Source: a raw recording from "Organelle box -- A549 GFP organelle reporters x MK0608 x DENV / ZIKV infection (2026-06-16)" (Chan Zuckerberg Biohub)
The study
Live human A549 lung adenocarcinoma cells carrying a GFP organelle marker and an mCherry virus reporter are filmed with or without dengue or Zika virus, and with MK-0608 (blocks viral genome replication) or its solvent DMSO.

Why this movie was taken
It is one of 9 fields of well A1, uninfected with DMSO, the baseline for the infected and drug-treated wells with this marker. Top left: GFP-SEC61B (endoplasmic reticulum), a maximum projection that may not span the whole cell depth. Top right: label-free phase, one plane. Bottom left: mCherry pAL40, a dengue infection sensor; from general knowledge, not the record, such sensors are anchored in the endoplasmic reticulum and move to the nucleus when cut by viral protease. Bottom right: merge, GFP green, mCherry magenta. Spinning-disk confocal, 0.353 µm per pixel; 4 frames at 0, 6, 12 and 18 h after the first. Cells may move, divide or detach unseen between frames. Contrast is fixed, gamma 0.7; bright parts can saturate; bleaching, drift and focus are uncorrected. Fields of one well may overlap and are not independent replicates. The movie was not chosen for what it shows and may be uneventful.

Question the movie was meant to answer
Without virus or drug, how are the endoplasmic reticulum marker and the sensor distributed in the cells, and do they, or the cells' number and shape, change over 18 h?

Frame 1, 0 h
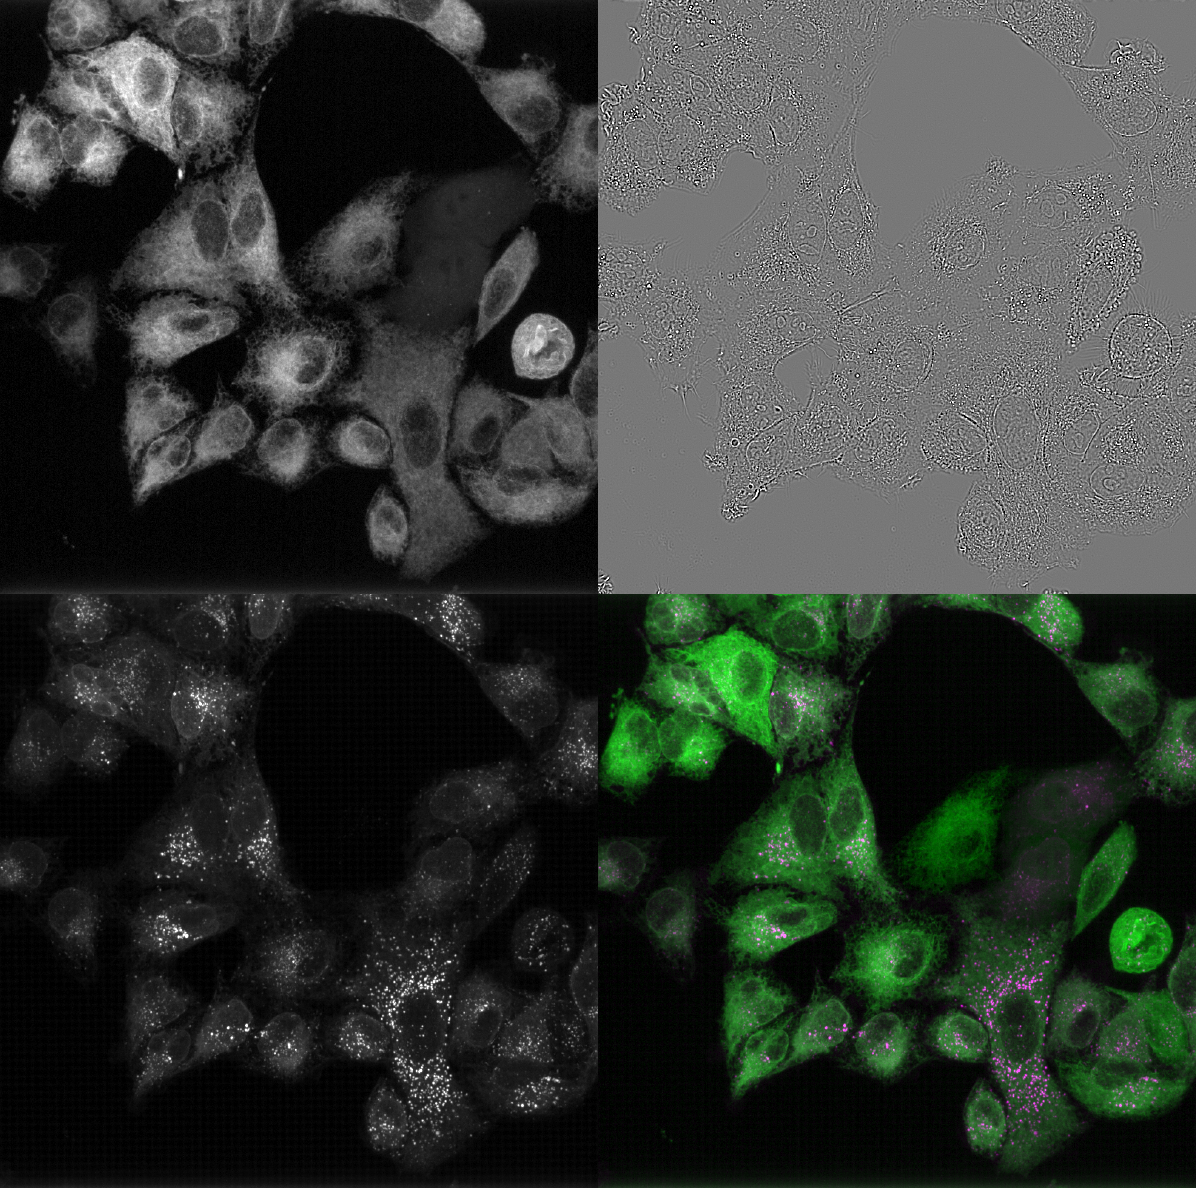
These A549 cells, epithelial-like lung cancer cells, carry two reporters. SEC61B belongs to the translocon, the channel that feeds new proteins into the endoplasmic reticulum (ER), so its GFP fusion marks that membrane, which is continuous with the nuclear envelope. Dengue replicates on ER membranes; in a sensor of similar design, its protease frees an ER-anchored fluorescent protein, which then enters the nucleus (PMC9640912). This uninfected DMSO well tests how stable both reporters are without that trigger.

The cells form loose, spread islands around bare substrate. Their ER is dense around the nucleus, rims it, and thins into a lacy periphery, as expected in interphase. Diffuse sensor is faint in the cytoplasm and at nuclear rims, and the haze over nuclei is about as weak as in the cytoplasm, consistent with largely uncut sensor. Its brightest signal is in puncta clustered beside nuclei, and spread through one large cell. These are probably lysosomes or autophagic bodies, because mCherry resists acid quenching (PMC3931630), although aggregates are possible; no marker here distinguishes them.

Expression differs between cells: one has ordinary SEC61B with almost no sensor, while two neighbours show sensor with almost no SEC61B. Two cells near the brightest SEC61B cell already have nuclei divided into several compartments. One rounded cell has no continuous nuclear rim, its ER is folded around an irregular ER-poor centre, and fine fibres tie it to the substrate. Together these favour mitosis, though rounding before detachment is not excluded.

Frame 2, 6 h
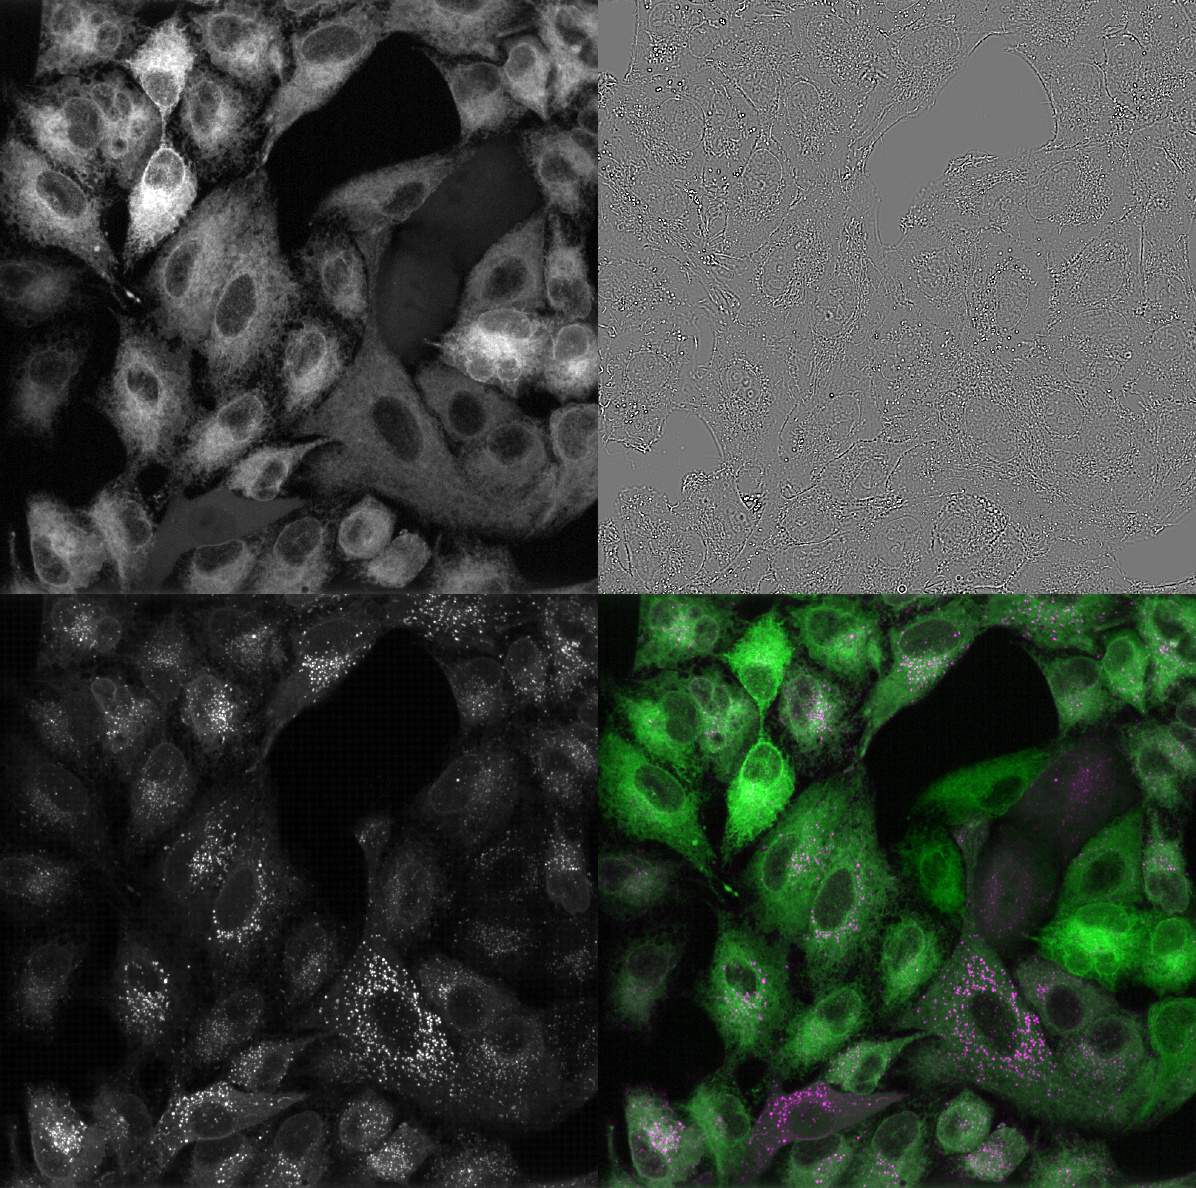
The population is spreading fast into free substrate: bare area falls from about a quarter of the field to roughly a twentieth, and cells rise from about 36 to 45. Most of the filling is along the lower part of the field, where a row of cells now occupies formerly empty substrate; they probably crawled in from outside, since the few cells nearby could hardly have produced them all in 6 h. The central gap narrows too.

Two bright SEC61B cells joined by a thin bridge are probably daughters of the bright cell seen there earlier, finishing cytokinesis with nuclear envelopes already rebuilt. The cell almost lacking sensor is likewise replaced by two, suggesting daughters inherit that balance.

Where the rounded cell stood there are now two spread, SEC61B-bright cells, both poor in diffuse sensor as it was, which favours mitosis over detachment. One has several rounded nuclear compartments outlined by ER, perhaps from faulty chromosome segregation, though lineage is uncertain across six hours. A cell beside the bridged pair still has the divided nucleus it had at 0 h.

The ER remains reticular. Nuclei show only the faint sensor haze seen before, so there is no sign of cleavage. In the large cell, puncta now lie closer around the nucleus, probably by vesicle transport as the cell reshaped.

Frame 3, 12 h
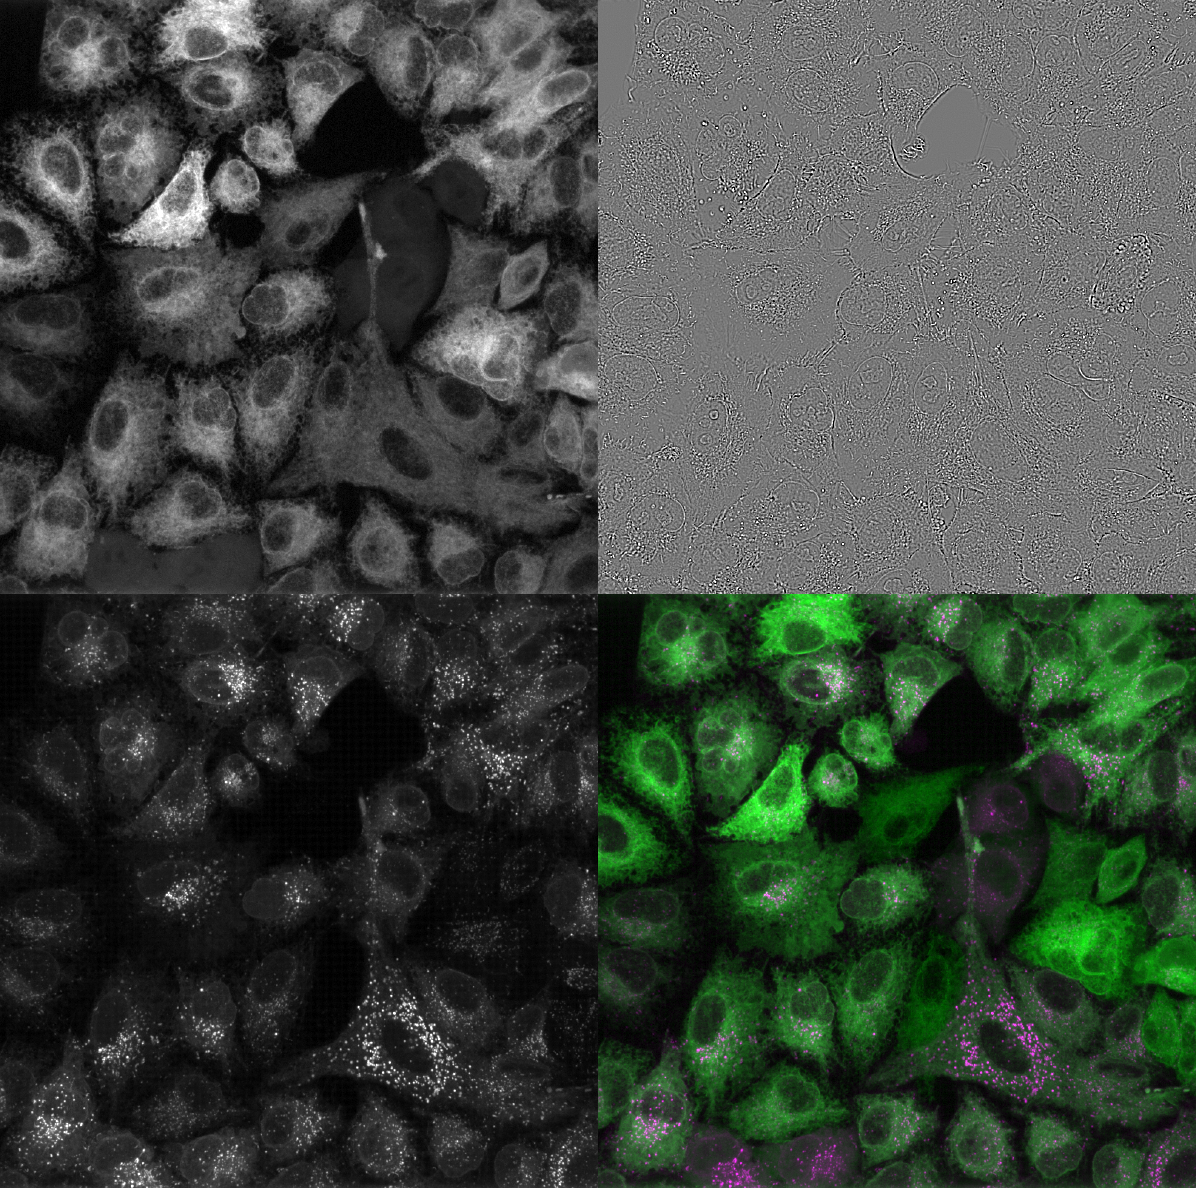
The population keeps growing and closing its free space: cells rise to about 56, and the central gap shrinks again, to roughly a fifth of its area at 6 h. The bright SEC61B pair no longer shows its bridge, and similarly bright cells now lie well apart, so abscission was probably completed and the daughters migrated away. The two cells almost lacking sensor have also separated. Three low-SEC61B cells now sit beside the large cell's strand where there were two, and near the lower edge two low-SEC61B cells rich in sensor puncta replace one, which suggests divisions that shared out both the expression balance and the vesicles, although cells may also have moved in. Two small, compact neighbours with re-formed nuclei may be another recent pair.

Cells with several nuclear compartments are still spread and ER-rich, so this abnormality has not been promptly lethal.

The large cell's arm toward the gap has narrowed to a thin strand that still contains ER and sensor, probably a trailing process being retracted as neighbours crowd in. Its puncta stay around the nucleus. The ER remains reticular, and no nuclei clearly gain sensor, so the baseline still shows no cleavage signal.

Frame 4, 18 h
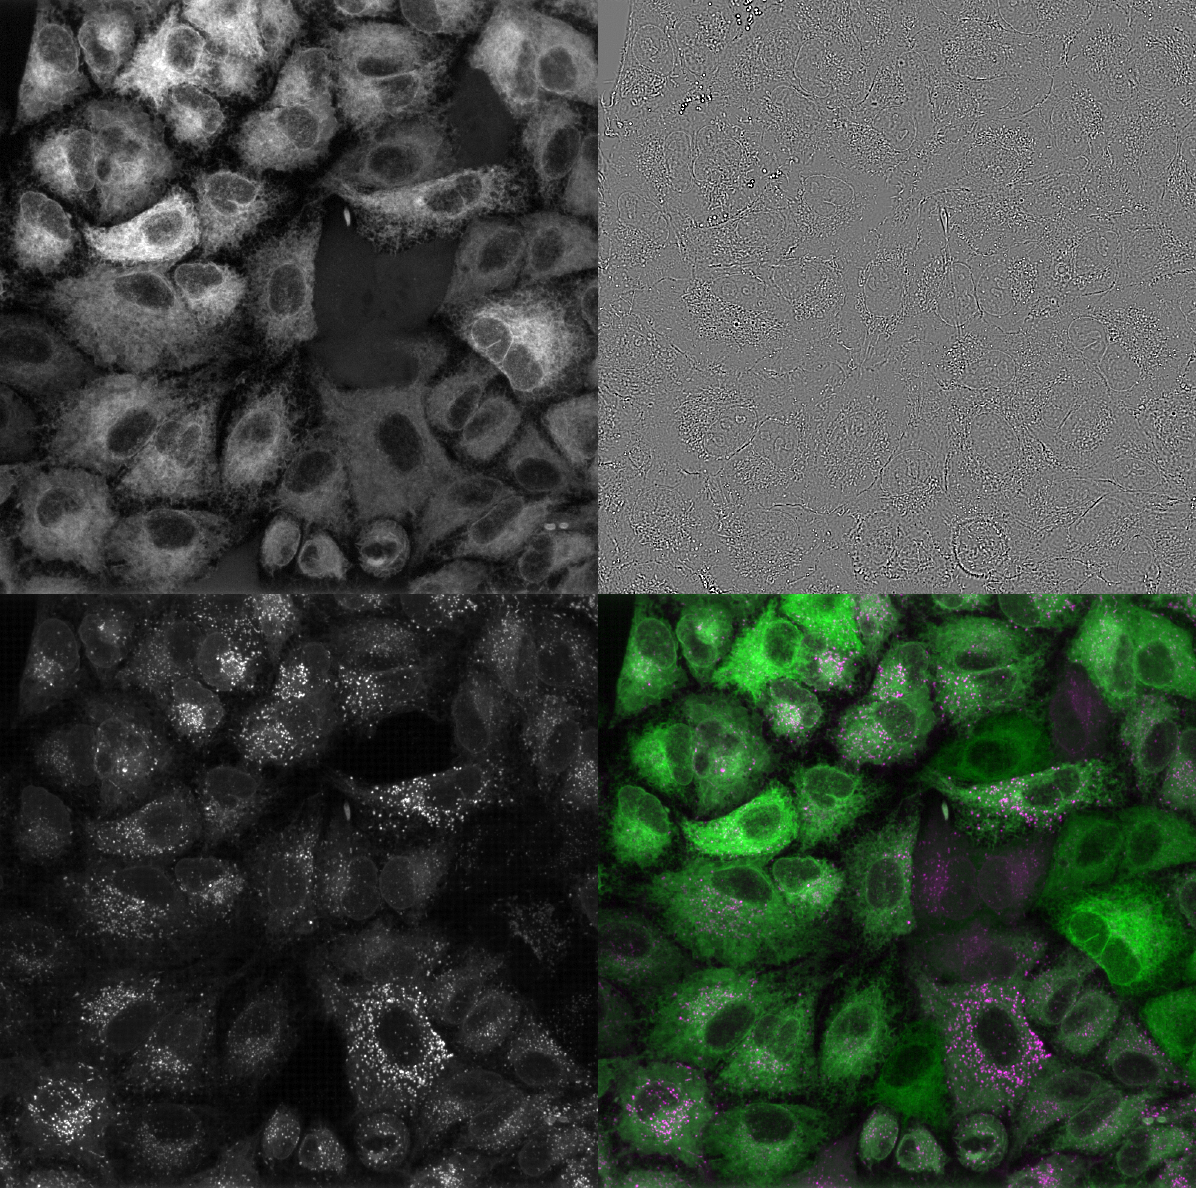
The cells have now closed the central gap and form a nearly continuous sheet of about 59 cells, with bare substrate left mainly at one edge. Migration contributed: a cell almost lacking sensor appears to have moved into the space, followed by a puncta-rich neighbour stretching along its edge. Division probably continues too. Near the lower edge, a rounded cell has its ER and sensor puncta pushed outward around a two-lobed, membrane-poor centre, with the densest ER and puncta on one side. This suggests mitosis, in which ER is kept out of the spindle region (PMC9066052), and two small cells beside it with complete nuclear rims may be recent daughters.

The large cell has lost its ER-filled strand and become more compact, so retraction is the likely explanation. A bright fragment near the old tip, with a thin fibre lacking visible ER still running back from it, is probably membrane left behind. Its puncta still ring the nucleus. Cells with divided nuclear compartments survive.

Over 18 h, then, crowding and cell shape changed most. The ER stayed reticular, expression differences persisted, and no nuclei clearly gained sensor. Puncta multiplied only in step with the cells, at about 41 per 1,000 µm² of cell area in every frame. This one field therefore gives a baseline of growth without evident cleavage, in which sensor puncta occur without virus.

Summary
Uninfected A549 cells kept their ER organised while they grew and spread. SEC61B marks the ER, which is continuous with the nuclear envelope. The mCherry sensor was faint in the cytoplasm and at nuclear rims, with bright puncta near nuclei. At 0 h, loose islands surrounded bare substrate, and a rounded cell was probably in mitosis. By 6 h, cells had filled most of the bare substrate, largely by probable migration from outside, and a thin bridge joined two bright cells, probably daughters finishing division. By 12 h the bridge was gone and similarly bright cells lay apart, while the large cell's arm had thinned to a strand. By 18 h, cells had closed the central gap, the strand had probably retracted, leaving a fragment and a thin fibre, and another rounded cell was probably in mitosis. Cell number rose from about 36 to 45, 56 and 59, through probable division and migration. Sensor puncta in the large cell gathered around its nucleus from 6 h onward.

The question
The movie partly answers the question. In all four frames, SEC61B forms a reticular ER in most cells, dense near nuclei and lacy outward, while the sensor is faint at ER-like sites and bright in perinuclear puncta. Puncta stay near 41 per 1,000 µm² of cell area. Nuclei carry a faint haze, generally comparable to or weaker than the cytoplasm, and none clearly gains sensor, so there is no evident cleavage. By contrast, in two dengue-infected DMSO fields of the same experiment, sensor fills many nuclei by 18 h, several times brighter than the surrounding cytoplasm. Expression varies between cells throughout. Crowding and shape changed most: bare substrate fell from about a quarter of the field to almost none. Four frames cannot establish division rates, lineages or brief sensor changes, and uncorrected bleaching and focus limit intensity comparisons. This is one field of one well, without a solvent-free control, so it cannot show that DMSO has no effect.

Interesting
1. Sensor puncta occur without virus. They could be lysosomes receiving sensor through ER turnover, since mCherry resists acid quenching (PMC3931630), or aggregates. Their presence is certain, their identity is not. LysoTracker or LAMP1 and LC3 labelling, with bafilomycin, would test this; puncta should not be scored as infection.

2. Cells seem to pass on their reporter balance. One cell with ordinary SEC61B and almost no sensor becomes two, and low-SEC61B cells also increase. In the latter, the weak GFP-channel signal is smooth, without clear ER and with nuclei barely darker than the cytoplasm, so it may be autofluorescence or free GFP. Inheritance is moderately likely; the smooth signal's cause is unknown. Frequent imaging, parental cells without reporters and GFP blots would test these ideas.

3. Cells with several nuclear compartments are present from 0 h onward, so the abnormality predates filming, and one appears at 6 h where the rounded cell stood. It may follow faulty chromosome segregation, although deep nuclear lobing is possible. In other human cells, misaligned chromosomes wrapped in ER during mitosis missegregate more and form micronuclei (PMC9066052). Persistence is likely, origin uncertain. A DNA label with imaging every few minutes could follow their formation and later divisions.

